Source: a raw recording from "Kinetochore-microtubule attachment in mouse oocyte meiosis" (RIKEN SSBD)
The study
The authors ask how the stability of kinetochore-microtubule attachments is regulated in space and time during meiosis I in mouse oocytes, looking at bivalent stretching, Aurora B/C kinase, and the phosphatase PP2A-B56.

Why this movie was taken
It is one of a set of recordings following PP2A-B56ε in living oocytes, with or without monastrol (a kinesin-5 inhibitor that prevents bipolar spindle formation). The file name contains "monastrol", but the set mixes both conditions and this oocyte's treatment is not recorded. Left: confocal fluorescence, maximum projection of 25 planes 1 µm apart; green is 3mEGFP-PP2A-B56ε (by the folder name); magenta is not named and marks chromosomes or kinetochores. Right: transmitted light, middle plane only. Field 30 µm. 44 frames about 15.1 min apart, 0 to 647.6 min; stage at the first frame not recorded. Ten frames are missing and black. Whole-field jumps are probably microscope re-centring. Images are smoothed, gamma 0.8, with one fixed contrast per channel for this movie; a weak channel can show mostly background, and bleaching is uncorrected. The projection hides depth. Nobody chose this recording for its content.

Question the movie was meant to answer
Where is PP2A-B56ε relative to the magenta-marked structures, and does its amount there change with time?

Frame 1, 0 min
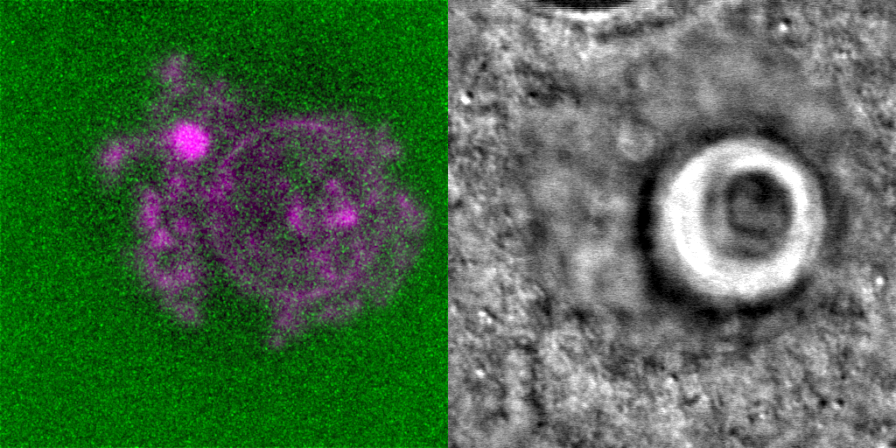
This is a fully grown or nearly grown mouse oocyte still in prophase I, with its germinal vesicle intact. In transmitted light the nucleus is a smooth area within granular cytoplasm, holding a large round nucleolus about 11 µm across. The magenta marker shows chromatin that is not yet condensed into bivalents: diffuse clumps and strands, a thin rim over the nucleolus, and one compact bright body beside it, probably clustered pericentromeric heterochromatin.

Once the oocyte resumes meiosis, the envelope breaks down, the homologue pairs condense into 20 bivalents, and microtubules assemble a spindle without centrosomes. From other work, Aurora B/C destabilises kinetochore-microtubule attachments and PP2A-B56 opposes it. PP2A-B56 has two docking sites in oocytes: BubR1 at the kinetochore and SGO2 at the neighbouring pericentromere, where it protects cohesin [PMC7072534]. In human mitotic cells the ε isoform favours the centromere over the kinetochore [PMC6398977], so either pool could appear here. The recording asks whether the phosphatase builds up as attachments mature; if monastrol is present, the spindle should not become bipolar and bivalents should not be stretched between two poles.

For now PP2A-B56ε is diffuse through the cytoplasm and appears lower over the nuclear region, with no clear enrichment on chromatin or the bright body. That suggests it is largely kept out of the nucleus, although the projection adds cytoplasm from above and below, and some of this weak signal may be background.

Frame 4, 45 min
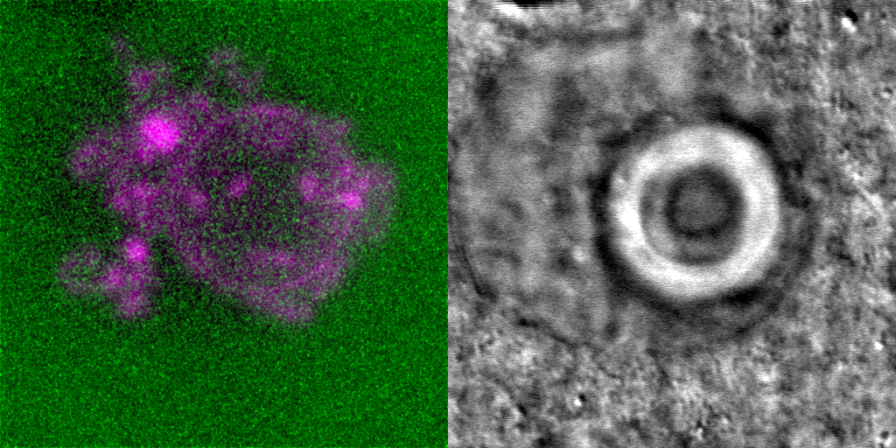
The oocyte is still in prophase I at 45 min: its germinal vesicle has not broken down. The nuclear envelope shows in transmitted light as a thin curved boundary around smooth nucleoplasm, and the nucleolus keeps its size and round outline. Because the nucleolus disassembles only around envelope breakdown, its persistence does not tell us whether Cdk1 activation has already begun.

Chromatin inside is mobile but not visibly condensing into bivalents. The bright heterochromatin-like body keeps its place beside the nucleolus, while smaller bright clumps have shifted toward the nucleolar edge and another compact spot has become clearer nearby. Slow turning of the nucleus or nucleolus, or local chromatin movement, could explain this; early compaction is possible, but the strands remain diffuse.

PP2A-B56ε remains cytoplasmic. Its low-signal zone is slightly wider, from roughly 8 to 9 µm in radius, but no deeper relative to the cytoplasm, so nuclear exclusion continues rather than strengthens; a change in how the stack cuts the nucleus could account for the width. No phosphatase gathers on the chromatin, as expected before kinetochores meet cytoplasm and microtubules.

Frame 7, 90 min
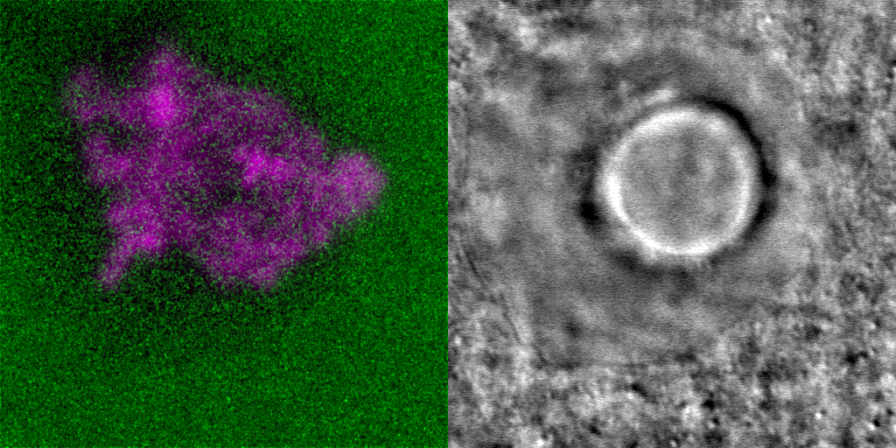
The oocyte remains in prophase I at 90 min: its nucleoplasm is still free of cytoplasmic granules and its nucleolus is intact. The inner ring in the nucleolus disappears between 60 and 75 min without a clear loss of its round outline. This is more likely a changed focal plane through a dense sphere than dissolution, so it is not evidence of meiotic resumption. The envelope outline looks rounded at 60 min and more angular by 90 min; the nucleus may be deforming under cytoplasmic forces, or the plane may cut it differently.

Chromatin rearranges around the nucleolus and has probably begun to compact: since 45 min its projected area has shrunk by about a tenth while its typical brightness has risen by about a tenth. A bright cluster appears over the nucleolus at 90 min. The chromatin is still hazy and no separate bivalents are visible, so motion or defocus could contribute.

PP2A-B56ε leaves a broader and deeper low-signal zone extending beyond the chromatin, about 10 µm in radius, which supports exclusion from the nucleus as a whole. A second dark patch beside the nucleus from 60 min is not nuclear: it belongs to a round body in the cytoplasm that also lacks the protein, probably an oil droplet left by injection or a vacuole. The phosphatase still shows no chromosomal enrichment.

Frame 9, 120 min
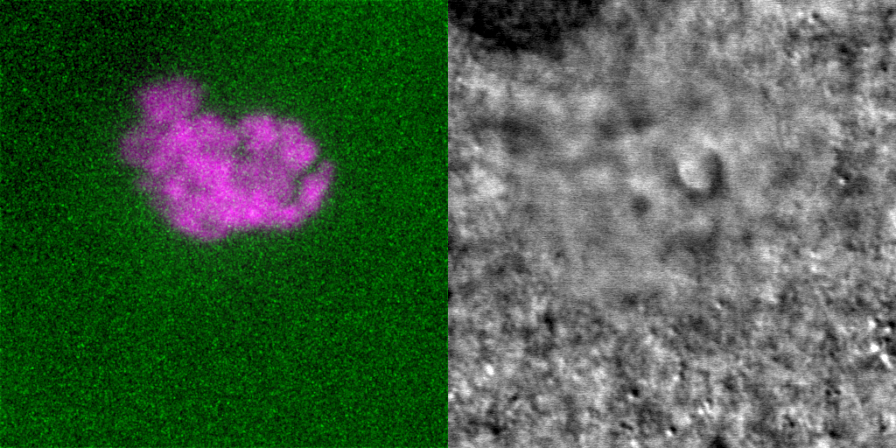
The oocyte has resumed meiosis: its germinal vesicle breaks down between 105 and 120 min. At 105 min the envelope still encloses smooth nucleoplasm and the large nucleolus, while the chromatin is separating into thicker lobes, probably as it condenses. By 120 min the envelope outline is gone, the nucleolus has dispersed, perhaps leaving the small round body as a remnant, and granules have only partly invaded the former nuclear area. This abrupt change fits Cdk1-driven disassembly of lamina and nucleolus.

The chromatin draws together from about 21 to 15 µm across and brightens into a lobed mass. Condensation and gathering both probably contribute; individual bivalents remain unresolved.

PP2A-B56ε floods the former nucleus, as expected once the nuclear barrier is lost. Its signal there goes from about a quarter of the cytoplasmic level at 105 min to slightly above it, by roughly a tenth, at 120 min. That small excess probably reflects soluble protein filling a region still poor in granules and organelles rather than binding to chromosomes. The only area still dark is the round body outside the old nucleus. No kinetochore-like spots stand out, although overlap with the strong chromatin signal could hide weak ones.

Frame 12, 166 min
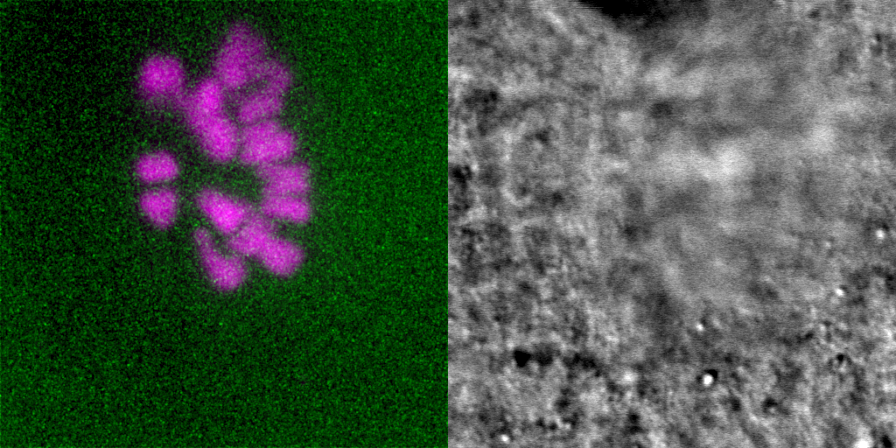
The oocyte has entered prometaphase I: its chromatin resolves from a merged mass into separate bodies that are probably bivalents, as condensation continues and chromosomes move apart. At 136 min thick rods show through the mass and one body lies alone; by 166 min at least a dozen compact bodies, mostly 2-4 µm long, are spread over about 18 µm around a more open centre. Some of the expected 20 bivalents probably overlap.

In mouse oocytes, microtubules first form an apolar sphere and chromosomes move along its surface into a belt [PMC12457643]. That probably drives this spreading: a smooth, granule-poor area lies next to and under the chromosomes. The thin arc around it at 136 min could be a remnant of the nuclear envelope or the edge of a microtubule-rich zone, so microtubules remain inferred and polarity cannot be judged. The round nucleolar remnant is no longer visible.

PP2A-B56ε stays diffuse but not uniform: it is highest, by about 10-20%, in this granule-poor zone beside the chromosomes. Exclusion of organelles from a growing spindle would raise any soluble protein there, so this need not be binding to microtubules. The cytoplasm as a whole has dimmed by about 30% since 120 min. No kinetochore-like spots rise above noise.

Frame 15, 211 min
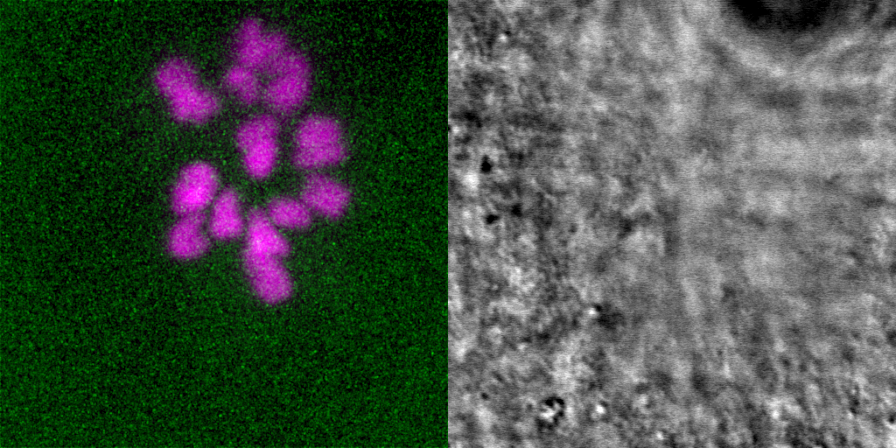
The oocyte is still in early prometaphase I, about 90-105 min after its envelope broke down. Its probable bivalents keep moving without gathering into a plate. They become plumper and better separated, consistent with further compaction: the crowded middle of the group resolves by 196-211 min into distinct bodies around small gaps. Two neighbouring bodies close up and appear as one by 196 min, perhaps a bivalent turning or two overlapping in projection. A rod-like pair also swings round by 211 min. The group as a whole barely expands, to about 19 µm long.

These individual shifts and turns probably reflect microtubule or motor forces and unstable early attachments. No shared stretching axis is visible, but mouse oocytes normally take hours to become bipolar, so this cannot yet reveal monastrol. The granule-poor zone remains beside and under part of the group.

PP2A-B56ε stays diffuse and, at 181-196 min, slightly higher in the granule-poor zone than in granular cytoplasm; by 211 min this difference has nearly gone. One speck on a bivalent at 196 min just exceeds noise but is not clear at 211 min. Any lasting recruitment is below detection here.

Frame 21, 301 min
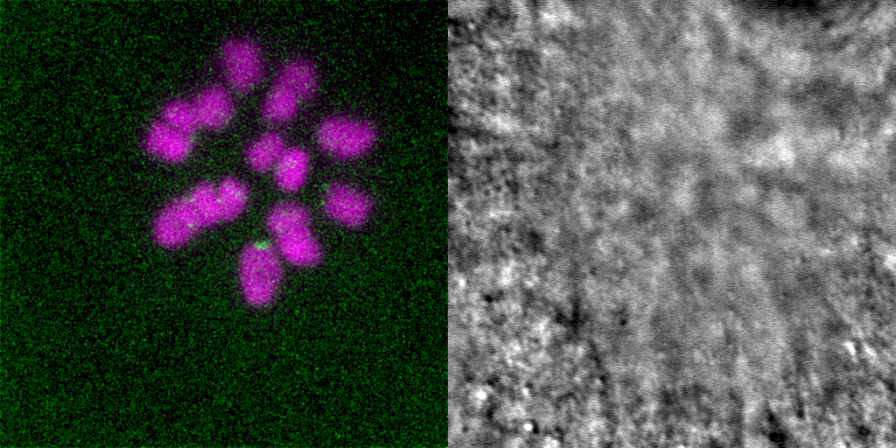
PP2A-B56ε now gathers at discrete sites on the chromosomes, the first lasting enrichment in this movie. At 226 min faint patches lie on bivalents in two parts of the group; by 241 min one site leads, with weaker specks on its neighbour, and by 271-286 min several other bivalents carry signal too. The leading site is a short bar capping its bivalent's inward-facing end at 301 min. The others sit mostly at inner ends or edges. Mouse centromeres lie near chromosome ends, so these are probably kinetochores or pericentromeres, with BubR1 and SGO2 as the likely docking proteins. The sites brighten while the cytoplasmic signal falls by about a third, so local recruitment explains them better than rising expression; bleaching or protein loss may explain the fall. Recruitment is uneven: the opposite end of the leading bivalent shows no comparable spot.

The bivalents, now compact ovals, separate further and spread into a loose rosette about 16 by 18 µm, many pointing toward its middle. About 3 h after envelope breakdown there is still no plate or shared stretching axis. Inward-facing kinetochores around a centre would suit a spindle kept from becoming bipolar by monastrol, but delayed bipolarity or a spindle seen end-on remains possible.

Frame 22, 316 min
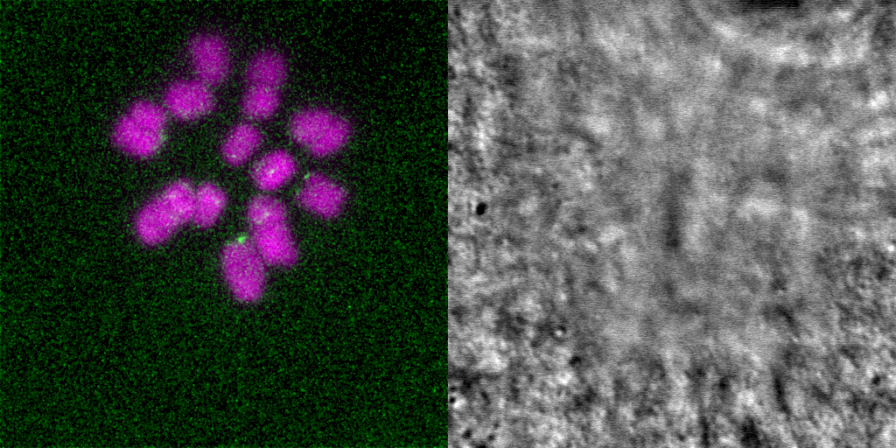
PP2A-B56ε stays concentrated at the sites where it first appeared, so this is sustained recruitment rather than a brief flicker. On the strongest bivalent, the short bar of about 1 µm tightens into a brighter spot of roughly 0.6 µm at the inward-facing tip. Its summed signal is almost unchanged, so sister kinetochores that turned or were drawn together, or a change of viewing angle, explain the brightening better than more bound phosphatase. A second bivalent's faint signal sharpens into a spot at its inward corner. Both spots sit at or just beyond the edge of the chromatin, which favours the kinetochore region over the chromosome arms. Weaker signal, clearly above noise in some places, also lies on several other bivalents, so recruitment is already spreading through the set.

The bivalents turn and separate slightly from their neighbours but keep the loose rosette, with no plate or shared stretching axis. They still lie over a granule-poor zone, probably rich in microtubules. The arrangement persists, but it does not yet distinguish a monopolar spindle from slow bipolarisation or an end-on view.

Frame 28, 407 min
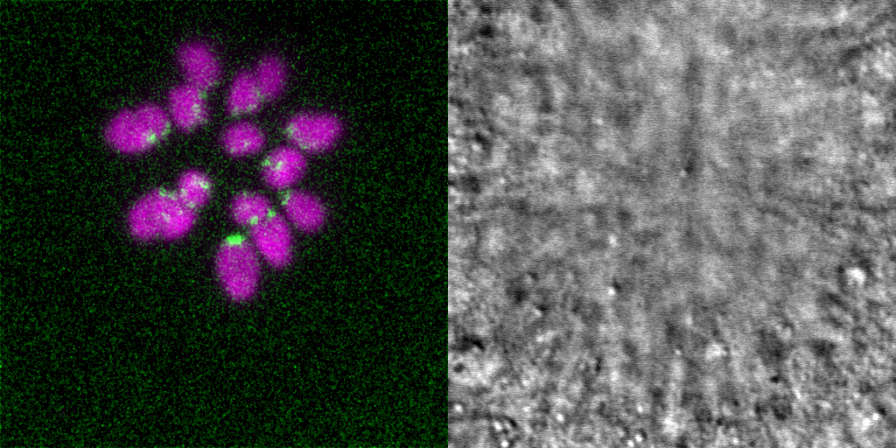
PP2A-B56ε accumulates across the chromosome set, no longer mainly on one bivalent. Its summed signal on the chromosomes rises about 2.5-fold from 316 to 407 min. The strongest site spreads out and dims briefly at 331 min, then recovers and grows into a bright bar about 1.2 µm wide by 407 min. From 346-361 min, spots become clearer on other bivalents; by 407 min most carry small spots or close pairs, largely at inward-facing ends. The pairs could be sister kinetochores, or homologous kinetochores that both face one pole, which would also explain the dim outer ends. The cytoplasm loses about a third of its signal meanwhile, which favours recruitment, perhaps as rising Cdk1 activity increases BubR1's binding of B56, or through SGO2. Opposing Aurora B/C, this should favour stable attachments, though neither activity nor stability is measured.

The bivalents turn locally but keep the rosette, with no plate or axis about 4.8 h after envelope breakdown. Inward-facing spots alone do not prove monopolarity: another oocyte of this set formed a similar ring, spots inward, and became bipolar about five hours after breakdown. The lasting rosette still suits a monopolar or apolar spindle, probably under monastrol, but slow bipolarisation is not excluded. If it is not bipolar, recruitment does not require bipolar stretching.

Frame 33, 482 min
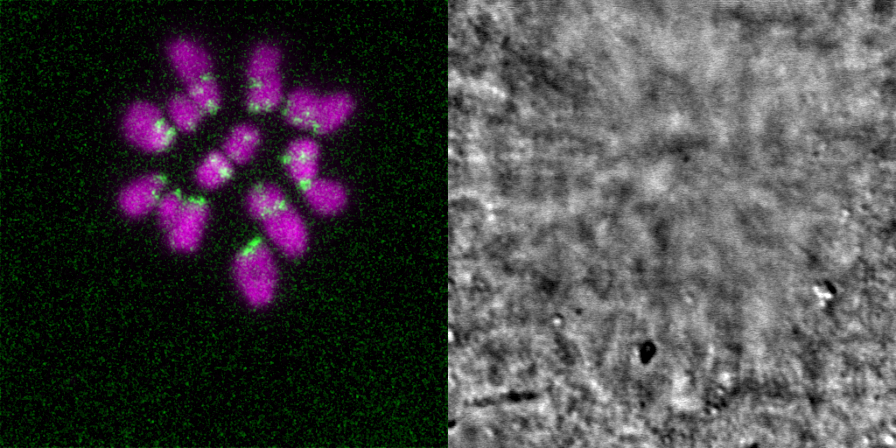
PP2A-B56ε continues to build up at kinetochore regions across the chromosome set, with summed signal up by nearly half since 407 min, while the strongest site changes mainly in shape. Spots or close pairs sharpen at the inward-facing ends of most bivalents by 452-482 min, including one near the centre that showed only faint signal at 407 min. The strongest bar lengthens from about 1.2 to 1.8 µm by 452 min and becomes thinner as it does so, with nearly constant summed signal, so kinetochores spreading apart or turning explain this better than extra binding. A bar that long, on one end of one bivalent, could hold both homologous kinetochores facing the same pole.

The rosette holds at about 16 by 18 µm roughly six hours after envelope breakdown, although bivalents turn and some separate. Two small central bodies with spots over them, about 4 µm apart with a chromatin-free gap until 437 min, draw together until they almost touch at 482 min; they are probably bivalents seen end-on. Faint radial streaks in the granule-poor zone suggest an aster. The persistence of this arrangement strengthens the reading that the spindle is not bipolar.

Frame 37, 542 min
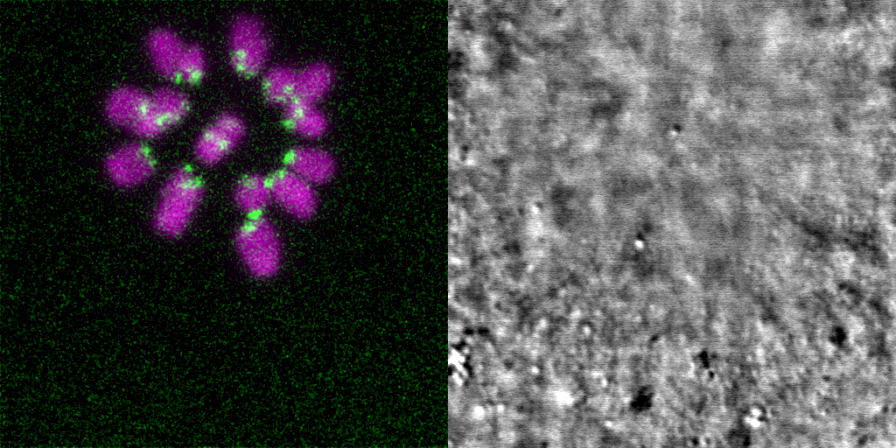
PP2A-B56ε keeps accumulating at kinetochore regions, with summed signal up by about a third since 482 min, and the chromosome set remains in a rosette about seven hours after envelope breakdown, so recruitment continues without visible biorientation. The strongest bar thickens by 512 min and separates by 542 min into a bright spot just beyond the chromatin and a dimmer patch on the bivalent's inner tip. This supports two kinetochores turning or moving apart, sisters or homologues, although the outer spot could partly belong to the adjacent bivalent. That site gains relatively little; most of the increase comes from other bivalents, whose inner-tip spots become brighter and more compact.

The bivalents pivot toward the common centre, and neighbours regroup, but the set stays about 15.5 by 18 µm with no plate. Forces toward and away from one pole are probably balanced. The two small central bodies close into one elongated outline about 4.5 µm long. They lay well apart with no chromatin between them until 437 min, so two bivalents meeting or overlapping fits better than halves of one bivalent. No homologues visibly segregate.

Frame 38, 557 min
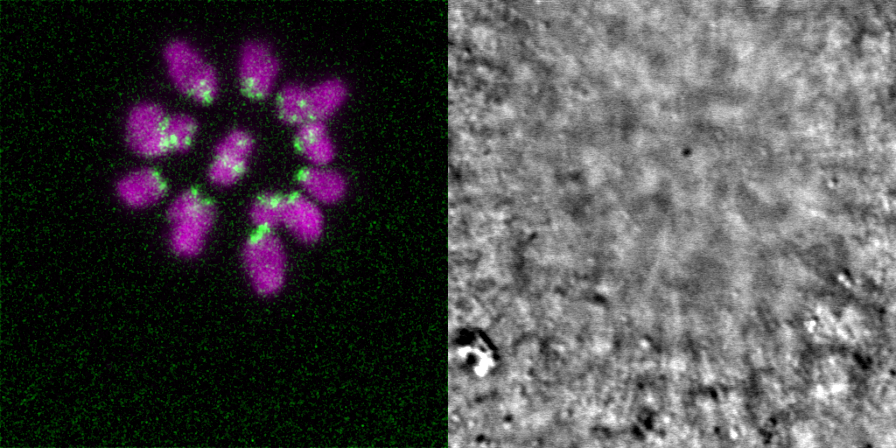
PP2A-B56ε stays at kinetochore regions while individual bivalents turn, so this interval shows continued movement around a stable arrangement rather than a new stage. The bright spot and dimmer patch on the strongest bivalent close back into one oblique bar about 1.7 µm long, resembling its earlier shape and capping the inner tip. Their separation at 542 min was therefore probably a temporary turn, and the outer spot now seems more likely to belong to this bivalent, although the bar still borders its neighbour. The dimmer part brightens on joining, so overlap or rotation explains this as well as recruitment.

Another bivalent swings into line with the centre, its two spots coming together at its inner tip, probably as microtubule forces reorient it. The set remains about 15.5 by 17.5 µm, with no plate, shared stretching axis or homologue separation. This still favours a monopolar spindle, with the phosphatase retained without visible biorientation. The projection cannot separate kinetochore signal from the nearby pericentromeric pool.

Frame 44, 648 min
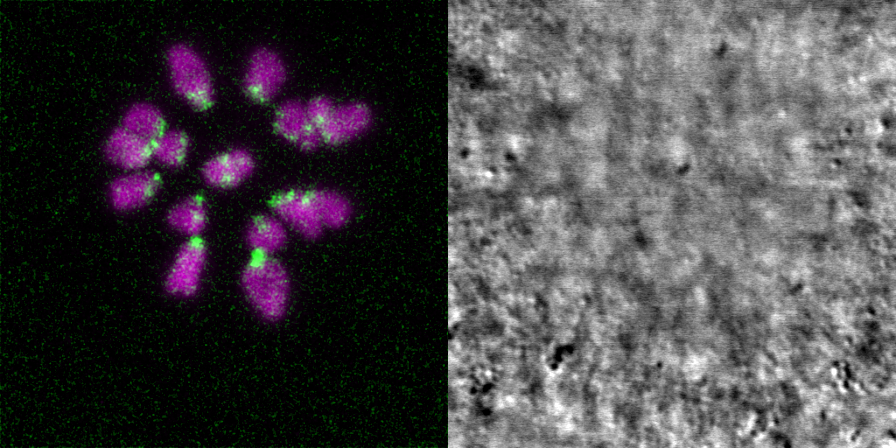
PP2A-B56ε stays on kinetochore regions to the end of the recording, nearly nine hours after envelope breakdown, while bivalents keep turning and moving outward around a common centre. Its summed signal has levelled off, changing by only a few per cent after 557 min, so the build-up appears to reach a plateau, although bleaching or continued cytoplasmic loss could limit it. At 587 min the strongest bivalent briefly draws clear of its neighbour with its bright bar still capping its own inner tip, settling the earlier doubt about ownership. That signal then breaks into patches and closes into a compact spot of about 1 by 1.4 µm by 648 min, so rotation probably explains much of its changing brightness.

An apparently single bivalent resolves into two bodies by 617 min, and a gap opens between them by 648 min. Each carries spots at its inward-facing side, so two overlapping bivalents fit better than separating homologues.

The rosette loosens to about 18 by 18.5 µm, mostly in the last step, without a plate, shared stretching axis or coordinated anaphase. This favours a persistent monopolar or apolar spindle, perhaps under checkpoint arrest, and suggests that PP2A-B56ε can accumulate and remain at kinetochores without visible biorientation. Whether it stabilises their attachments here is not shown.

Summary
This mouse oocyte leaves prophase arrest and enters meiosis I, but shows no bipolar alignment or anaphase. From 0 to 105 min the germinal vesicle is intact and PP2A-B56ε is largely kept out of it. Between 105 and 120 min the envelope and nucleolus break down, chromatin condenses, and the phosphatase floods the former nucleus, where it is briefly slightly higher in the granule-poor zone around the chromosomes. Probable bivalents separate by 166 min and form a loose rosette by 301 min.

PP2A-B56ε becomes detectable on chromosomes at 226-241 min, about two hours after breakdown, with one bivalent leading. It spreads to most of the set by 407 min, keeps rising to about 540-590 min, and then levels off until 648 min. BubR1 at kinetochores and SGO2 at pericentromeres are both known to recruit PP2A-B56 in oocytes [PMC7072534], and in human mitotic cells the ε isoform favours the centromere [PMC6398977]. It should oppose Aurora B/C and favour stable attachments if it acts at the kinetochore; this movie measures none of these activities.

The bivalents keep turning around a common centre, their spots mostly facing inward, and the rosette loosens at the end. Three other oocytes of the set become bipolar, at least two of them within about three to five hours of breakdown. Nine hours without an axis therefore favours a monopolar or apolar spindle, probably under monastrol, although microtubules and treatment were not recorded here.

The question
The movie answers where and when well, and how much only in relative terms. PP2A-B56ε shows no detectable chromosomal enrichment at 0 or 120 min. At 301 min it caps the inward end of one bivalent, with weaker sites on several others, and by 407-482 min most bivalents carry spots or pairs at their inner ends or edges, still present at 648 min. Summed signal on the chromosomes rises about sixfold from 301 to 542 min and then stays nearly flat. Over the recording the cytoplasm loses most of its signal, so recruitment is far better supported than rising expression; bleaching and protein loss are not separated, and the brightest spots reach the display limit. Rotation and overlap change individual spots. In the other three oocytes the signal appears within about an hour of breakdown, peaks early, and falls several-fold as they become bipolar, at sites that end up at opposite ends of the bivalents. That differs from the slow, late build-up here and would fit retention without biorientation, but contrast is set separately for each movie and treatments are unknown, so the effect of stretching is not settled. Without a kinetochore marker, kinetochores and pericentromeres are not separated.

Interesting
1. PP2A-B56ε marks inner ends while outer ends stay dim. Both homologues may face one pole, or outward kinetochores may recruit less. The asymmetry is fairly certain, its cause is not; another oocyte showed the same inward pattern before becoming bipolar. Imaging CENP-C and microtubules in 3D would locate all kinetochores and their attachments.

2. One bivalent leads recruitment, brightest from 241 min, although others carry faint signal at about the same time and catch up later. Its kinetochores may differ in size, docking proteins or attachment, or simply be better oriented. I am moderately sure of the early lead and unsure of any intrinsic difference. Chromosome-specific labels, with BubR1, SGO2 and CENP-C intensities measured in 3D across many oocytes, could test this.

3. The rosette loosens from about 15.5 by 17.5 µm at 557 min to 18 by 18.5 µm at 648 min, without homologue separation. Polar ejection forces may increase or poleward pulling weaken, but flattening or rotation could also explain it. I have low confidence, as most change occurs in the last step. Longer 3D tracking with labelled microtubules and chromokinesin (Kid) inhibition could test it.

